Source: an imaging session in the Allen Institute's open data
# A motor cortex neuron that fired after the reward it was meant to earn

A mouse was offered water on one condition: a single chosen neuron in its motor cortex had to become active. The mouse collected 73 rewards, and the neuron was busiest when rewards came fastest. That looks like control of a neuron. Mostly, the order of events was the reverse. The cell fired about two seconds after the water arrived, together with a group of neighbours that became active as drinking ended. Many of the rewards were owed largely to measurement noise and a low threshold.

Noradrenergic axons from the brainstem ran through the same patch of cortex, and they kept a different schedule. They peaked as the water spout arrived and were subsiding by the time the chosen cell fired. Their four largest surges came with movement and no reward, and preceded bursts in a handful of otherwise quiet neurons.

## The circuit and the task

Layer 2/3 of motor cortex is a network of interconnected excitatory and inhibitory neurons. It combines input from sensory cortex and thalamus, and it drives the deeper neurons that send commands out of cortex. It also receives thin, wandering axons from the locus coeruleus, the brainstem nucleus that supplies the cortex with noradrenaline. In other work these axons track arousal and movement (Collins and colleagues, eLife, 2023), and stimulating them speeds plasticity in visual cortex (Jordan and Keller, eLife, 2023). They are therefore candidates for telling a cortical circuit when to learn.

This session followed 167 neurons, probably mostly excitatory, about 200 micrometres deep in the primary motor cortex of a six-month-old female mouse. A two-photon microscope imaged a field half a millimetre across 19 times a second for 24 minutes. The neurons carried a red calcium indicator, jRGECO1a, and the noradrenergic axons a green one, jGCaMP8s. Both brighten when a cell fires. Percentages of brightening below are relative to a neuron's baseline or to the axons' running average, and a "burst" is a calcium rise that stands clearly above noise.

Each of 125 completed trials began with a tone and the spout out of reach. Whenever the chosen cell, the conditioned neuron, was brighter than a threshold, a motor brought the spout closer, and the brighter the cell, the faster it came. If the spout arrived within ten seconds, a lick released water. The next trial then waited until two seconds after the cell had dropped below threshold. In published work on this task, with a different indicator, mice raise the conditioned neuron's activity within tens of trials, and brief bursts carry the spout most of the way in the last second before reward (Daie and colleagues, bioRxiv, 2026). How much practice this mouse had had is not recorded.

## The conditioned neuron fired when it could not move the spout

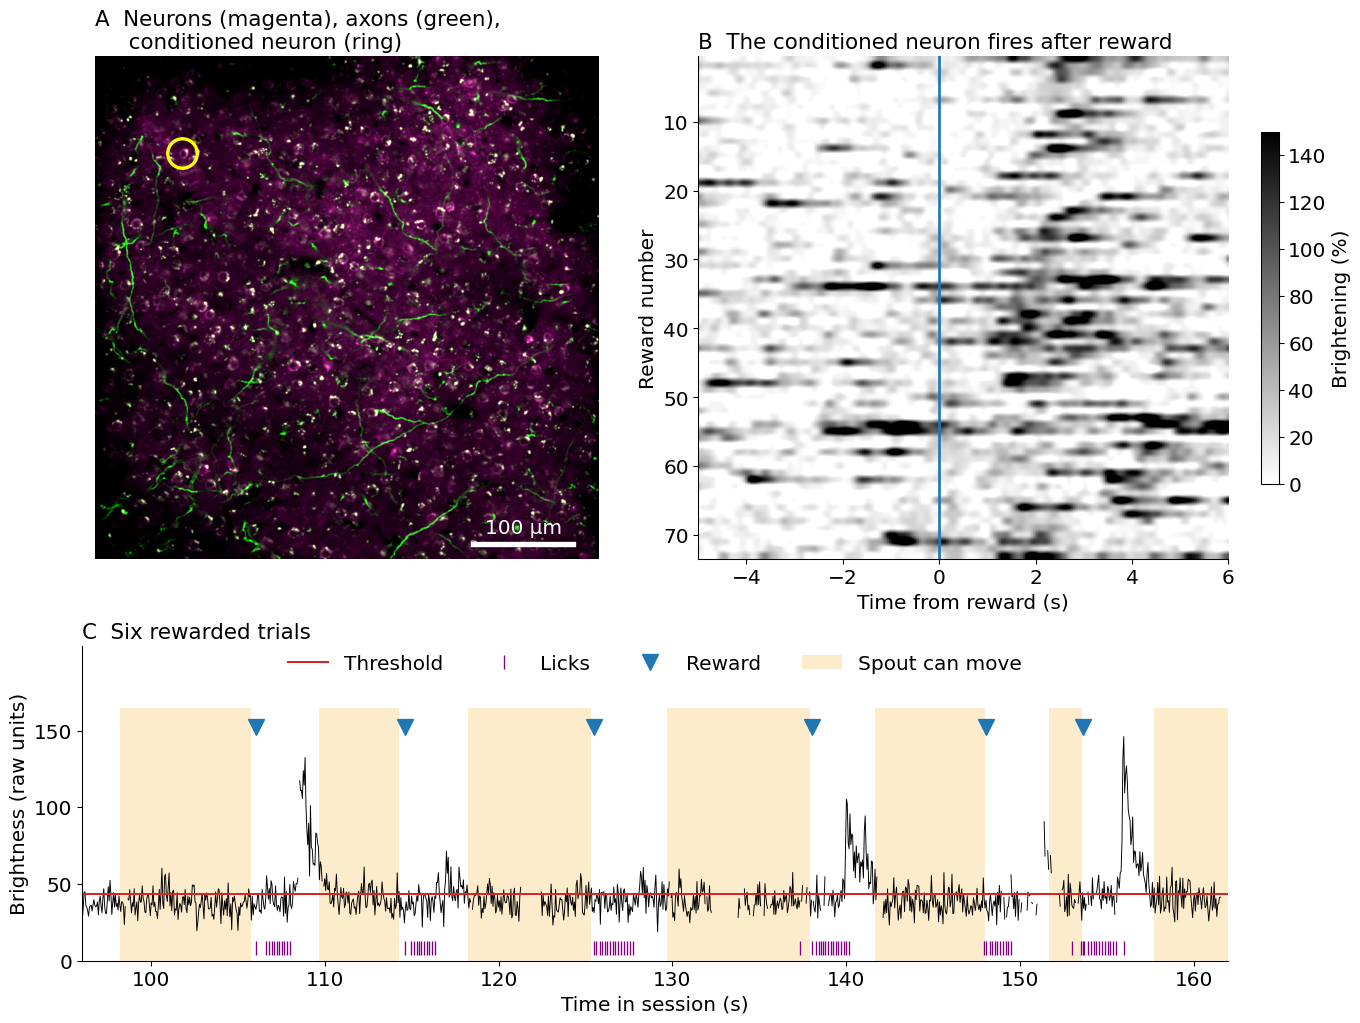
*A: the field. White specks are fluorescent deposits, presumed inert. B: the conditioned neuron around every reward. C: its brightness as the apparatus saw it, with gaps where the live record skipped frames.*

The conditioned neuron was a lively cell, the twentieth most active in the field, with 130 bursts that typically lasted 1.4 seconds and nearly doubled its brightness. It was bursting one to four seconds after 59 of the 73 rewards, but at the same delay after only 11 of the 52 misses. Between two and three and a half seconds after a reward it was on average 34% brighter than before; after a miss the figure was under 2%.

The periods in which it could move the spout made up two thirds of the session, yet held only 18% of its burst activity. The pauses after reward, which its own firing prolonged, held 72%. A fixed window one to four seconds after reward covered 15% of the session and still held half.

Some of this late firing paid off on the next trial. The spout arrived in under two seconds on eight trials. All eight followed a reward, and in all eight the cell was already bursting when the tone sounded. The best performances of the session were thus probably the aftermath of the previous drink.

Evidence for learning was weak. Over the first 47 trials, the cell's activity while it could move the spout drifted upward, but no more than chance allows (rank correlation 0.15, p = 0.3). Its activity in the last second of successful trials did rise (0.35, p = 0.03), but the task was getting harder, so success itself required more.

## Rewards drove the bursts more than bursts earned rewards

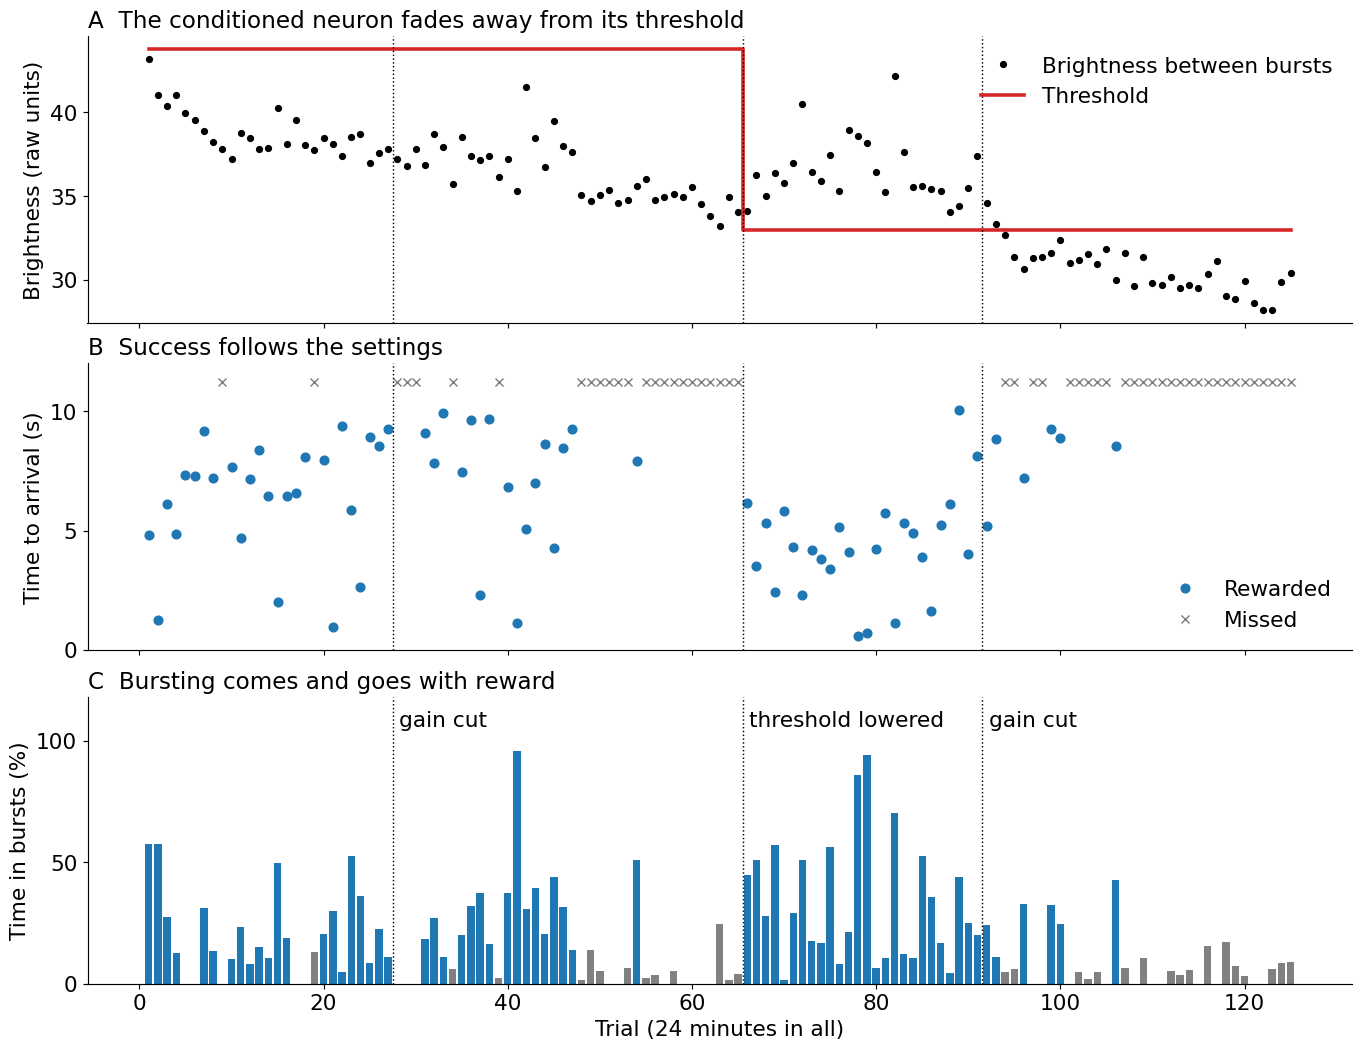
*The whole session. "Gain" is the spout's speed for a given brightness above threshold. In C, blue trials were rewarded and grey trials missed.*

On 25 of the 73 rewarded trials the spout arrived without any detectable burst, and on 16 even by a lenient standard. It could do so because the threshold lay inside the noise. The cell's resting brightness began at about 41 units and flickered by about 7 from frame to frame, while the threshold stood at 44. The flicker was almost independent between frames, as photon noise is and calcium signals are not. Each upward flicker nudged the spout forward, and downward flickers cost nothing. On the median rewarded trial, bursts supplied an estimated third of the drive to the motor; weaker firing may have added a little.

Meanwhile the image faded. The neurons lost a median 23% of their brightness, and the axons and inert specks each lost 24%, which suggests an optical cause. The conditioned neuron sank away from its threshold, and the gain was also cut. Success fell from 25 of the first 27 trials to 1 of the 18 trials from 48 to 65. On trial 66 the threshold was lowered below the cell's resting brightness, and the mouse at once succeeded 26 times in a row. After a second cut in gain and further fading, it succeeded on only 6 of the last 34 trials. Fading, noise and the settings alone, with no neural activity, would rank a rewarded trial above a missed one 87% of the time.

The lowered threshold restored reward from outside the brain. The neuron had spent 7% of its time bursting during the run of failures. When rewards returned it spent 33%, and once they had ceased for good, 5%. Its late response was just as large after rewards that no burst had earned. Reward, or the behaviour that goes with it, was very probably driving the cell.

The cell was not irrelevant to success. Bursts supplied most of the drive on 24 rewarded trials. Bursting within trials, at least six seconds clear of the last reward, also rose after the threshold was lowered, from 3% to 8% of the time, although not consistently. A plausible guess is that the mouse had little to learn from: when noise moves the spout, its approach says little about what the neuron just did.

## Three waves of neurons span each drink

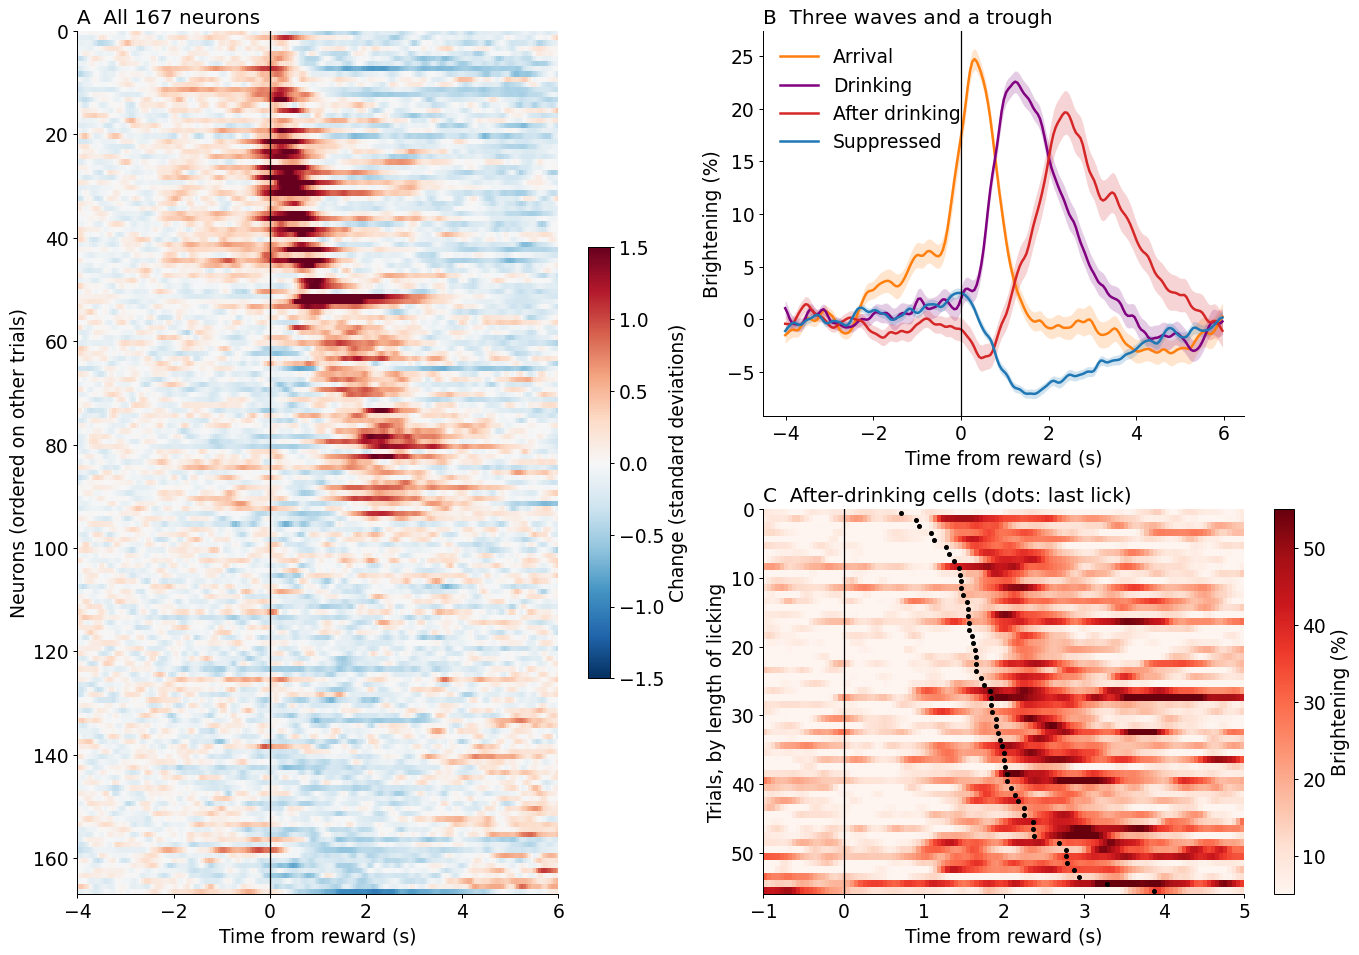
*A: average responses on half the rewards, with cells ordered by the other half. B: group averages with standard errors. C: the last group, leaving out the conditioned neuron, on single trials.*

The surrounding circuit was also organised around the reward. Of the 167 neurons, 121 changed their activity then, and 90 were excited. These changes exceeded those at randomly shifted times and depended little on how the glow of surrounding tissue was subtracted. By contrast, almost no neurons responded detectably to the tone on trials that followed a miss.

The excited cells formed a sequence that divides roughly into three waves. Forty-seven arrival cells began to build about two seconds before the water and peaked 0.3 seconds after it. Twenty-three drinking cells peaked at about 1.3 seconds, during a bout of licking that lasted about two seconds. Twenty after-drinking cells, the conditioned neuron among them, peaked at about 2.4 seconds. The cells largely kept their order from one half of the rewards to the other (rank correlation 0.65). The three groups were intermingled, with at most a faint clustering of the arrival cells.

The arrival cells did not need water. On 38 of 45 missed trials in which the tongue never touched the spout, they were more active at the end of the trial than near its start, by about 6%, compared with 20% at a reward. They probably reflect sensing the approaching spout or reaching for it with the tongue. The later waves were essentially absent on misses. The simplest reading is that the sequence follows the successive movements of getting a drink and the sensations that those movements produce.

## The last wave follows the end of licking

Licking bouts varied in length, which separates cells timed to the water from cells timed to the mouse's own actions. The arrival cells peaked at the same moment however long the mouse went on to lick. The after-drinking cells peaked later after longer bouts, a median 0.5 seconds after the last lick. On 36 of the 56 trials where the end of the bout could be seen, their peak fell 0.2 to 0.8 seconds after it. About 17 such trials would be expected if peak time and bout length were unrelated.

The group was already halfway to its peak at the last lick, but no more active than at the same moment in bouts that went on. It therefore more likely follows the stop than causes it. Cerebellar Purkinje cells, which in other work ramp up before a bout ends, are better candidates for ending it (Gaffield and colleagues, eLife, 2022). The cortical cells might accompany swallowing, wiping the mouth or resettling the paws. Without video this is a guess.

The conditioned neuron was a loose member of the group. Its activity correlated with that of the other 19 at 0.55, against 0.24 with the arrival cells, but its own peaks were not reliably tied to the last lick. Even so, it probably shares much of their input. To use this cell well, the mouse might have had to summon before the reward a pattern of activity that normally comes after it.

## Activity stays sparse, some cells fall quiet, and little adapts

Although most neurons had some relation to reward, few were active at any moment. The median cell produced 1.6 bursts a minute, and a typical burst lasted 1.1 seconds and reached 80% above baseline. The busiest tenth of the cells produced 37% of all bursts. About 6% of neurons were bursting at a given instant while the mouse waited, and only 12% at the height of the reward response. Isolated spikes mostly escape this measurement, so these figures describe the larger events.

Thirty-eight neurons, 23% of the population, were suppressed during or just after drinking. Their time in bursts fell from 7.3% while the mouse waited to 2.5%. The median cell dimmed by only 5%, and the most strongly suppressed by 38%. Inert specks dimmed by about 2% at the same time, so brain movement or blood flow could contribute to the weakest cases, but hardly to the loss of bursts. Seven cells were excited at arrival and then suppressed. Local inhibition recruited by the drinking cells could do this, as could the withdrawal of an input that is present during waiting.

The waves barely wore down. The arrival cells responded to all 73 rewards, rising 20% above their pre-reward level for the first 15 and 17% for the last 15. The after-drinking cells went from 18% to 16%, and the drinking cells grew slightly. Recent history had a modest effect, reliable only in the after-drinking wave, which was larger after a longer wait since the previous reward (rank correlation 0.37). That could be recovery from adaptation, or simply a more eager mouse.

## Noradrenergic axons keep time with the arrival cells

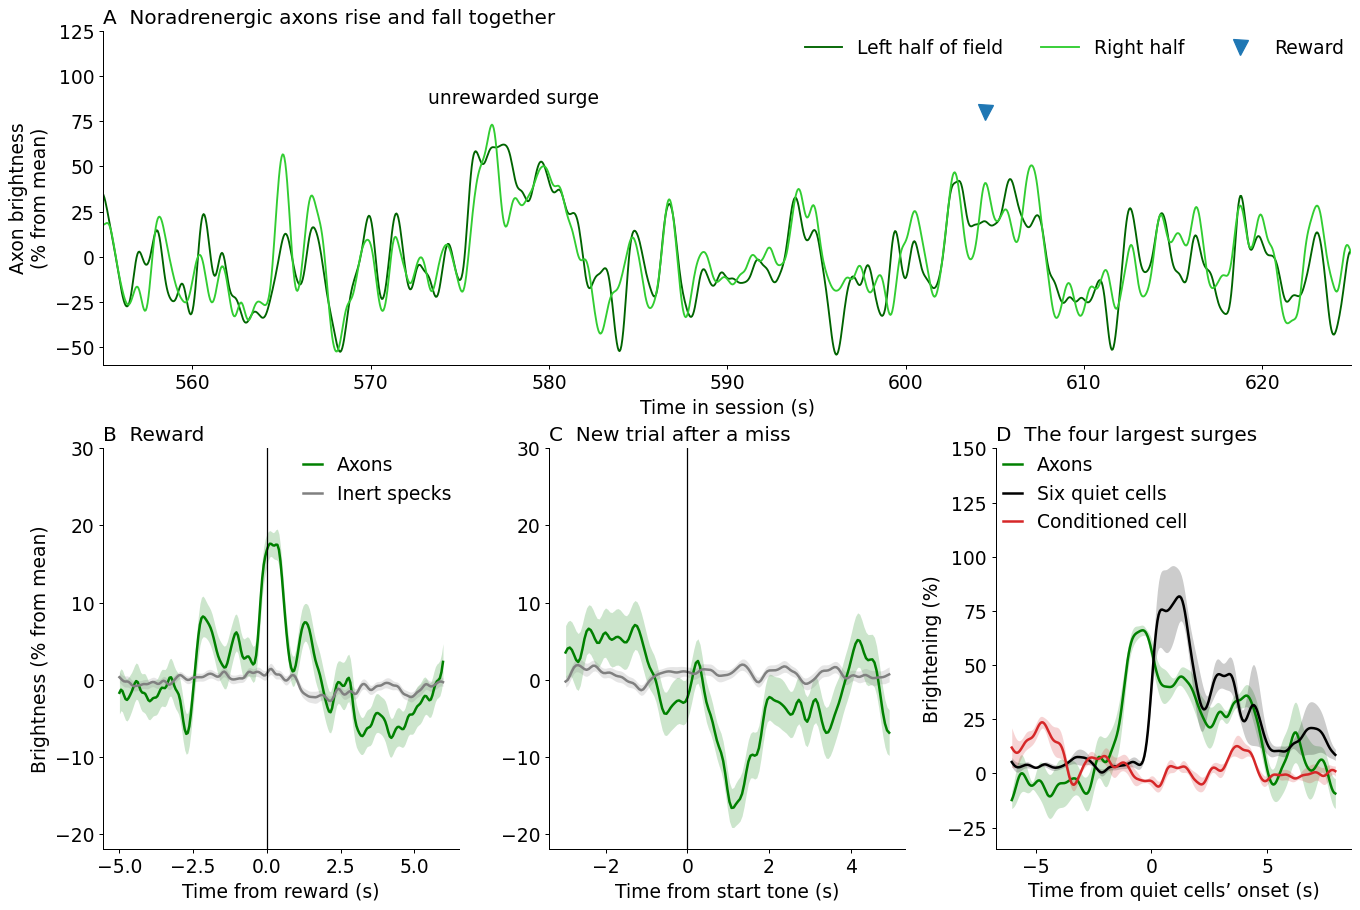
*A: axons in the two halves of the field, measured separately. B and C: averages with standard errors, with inert specks as a check on artefacts. D: the four largest surges, aligned to the neurons that followed them.*

The axons could be measured only as a pool, from about a hundred small patches that they crossed. They were never still. Their brightness swung by roughly 20% around its mean, in pulses lasting about a second, and axons in the two halves of the field swung together (correlation 0.69). The agreement remained at 0.60 after allowing for image motion and background signals. Shared input to locus coeruleus neurons would produce this, but so would a few axons branching across the whole field.

The axons brightened by 18% at reward, with a rise on 65 of the 73 occasions, while the inert specks changed by about 1%. The rise began before the water, so it cannot be only a response to taste. It appeared on both sides of the field and showed no steady decline over the session. By three to four seconds after reward the axons had fallen 6% below their mean.

Their closest partners among the three waves were the arrival cells. Axons and arrival cells correlated at 0.46, and still at 0.40 on missed trials far from any reward; chance gives less than 0.1. The correlation was only 0.17 with the conditioned neuron and 0.10 with the other after-drinking cells. The axons followed small movements of the brain, a rough sign that the mouse was moving, at least as closely (0.4 to 0.6 on missed trials). Axons and arrival cells probably share a drive related to alertness and action.

The start of a trial did not rouse the axons much. After a miss, when the spout withdrew and the tone sounded, they dipped, by an average 11% in the second around the trough. The dip was clearer early in the session. It could reflect a lowered expectation of water, or the mouse going still.

Relative to the inert specks, average axon brightness stayed within 3% of its overall level through runs of success and runs of failure. And a large axon response to one reward did not predict a rise in the conditioned neuron's activity on the next trial (rank correlation −0.09), although a session with so little learning is a weak test of a teaching role.

## The largest surges precede a different set of neurons

The four largest sustained surges in the axons all came without reward: three on missed trials, and the last just after the task had been switched off. Averaged over a couple of seconds, they reached roughly 40 to 50% above the mean, compared with 10% for the median reward and about 35% for the largest. The tongue touched the spout only once in the three episodes during the task.

Between 1.1 and 2.4 seconds after each surge began, a scattered set of neurons came alive. The six clearest were picked out by their shared firing, without reference to the axons. They barely changed at reward, but in these episodes they often doubled or tripled in brightness. The conditioned neuron stayed silent, and the three reward groups stayed near their average levels.

The brain began to shift as each surge began, and the inert specks dimmed by 8 to 16%, so the size of the surges is uncertain. A shift of focus is unlikely to explain the neurons, which produced sharp bursts at different moments from one another. The probable cause is a vigorous movement, such as struggling or grooming, with the locus coeruleus active as it begins. Four episodes cannot show that noradrenaline recruited these cells. They do suggest that strong activity in these axons has no fixed cortical partner: it accompanied one set of neurons at the spout and another set here.

## What this session suggests

In this one mouse, a patch of layer 2/3 divided each reward into arrival, drinking and aftermath, and the neuron chosen to earn the reward belonged to the aftermath. The noradrenergic axons peaked with the first wave, about two seconds before that neuron did. If noradrenaline acts briefly and strengthens whatever has just been active, it would have favoured the arrival cells and largely passed over the conditioned neuron. That is a hypothesis, since nothing here manipulated the axons or measured synapses. It predicts that, with the threshold held clear of the noise, a mouse should learn to control an arrival cell more readily than an after-drinking cell.

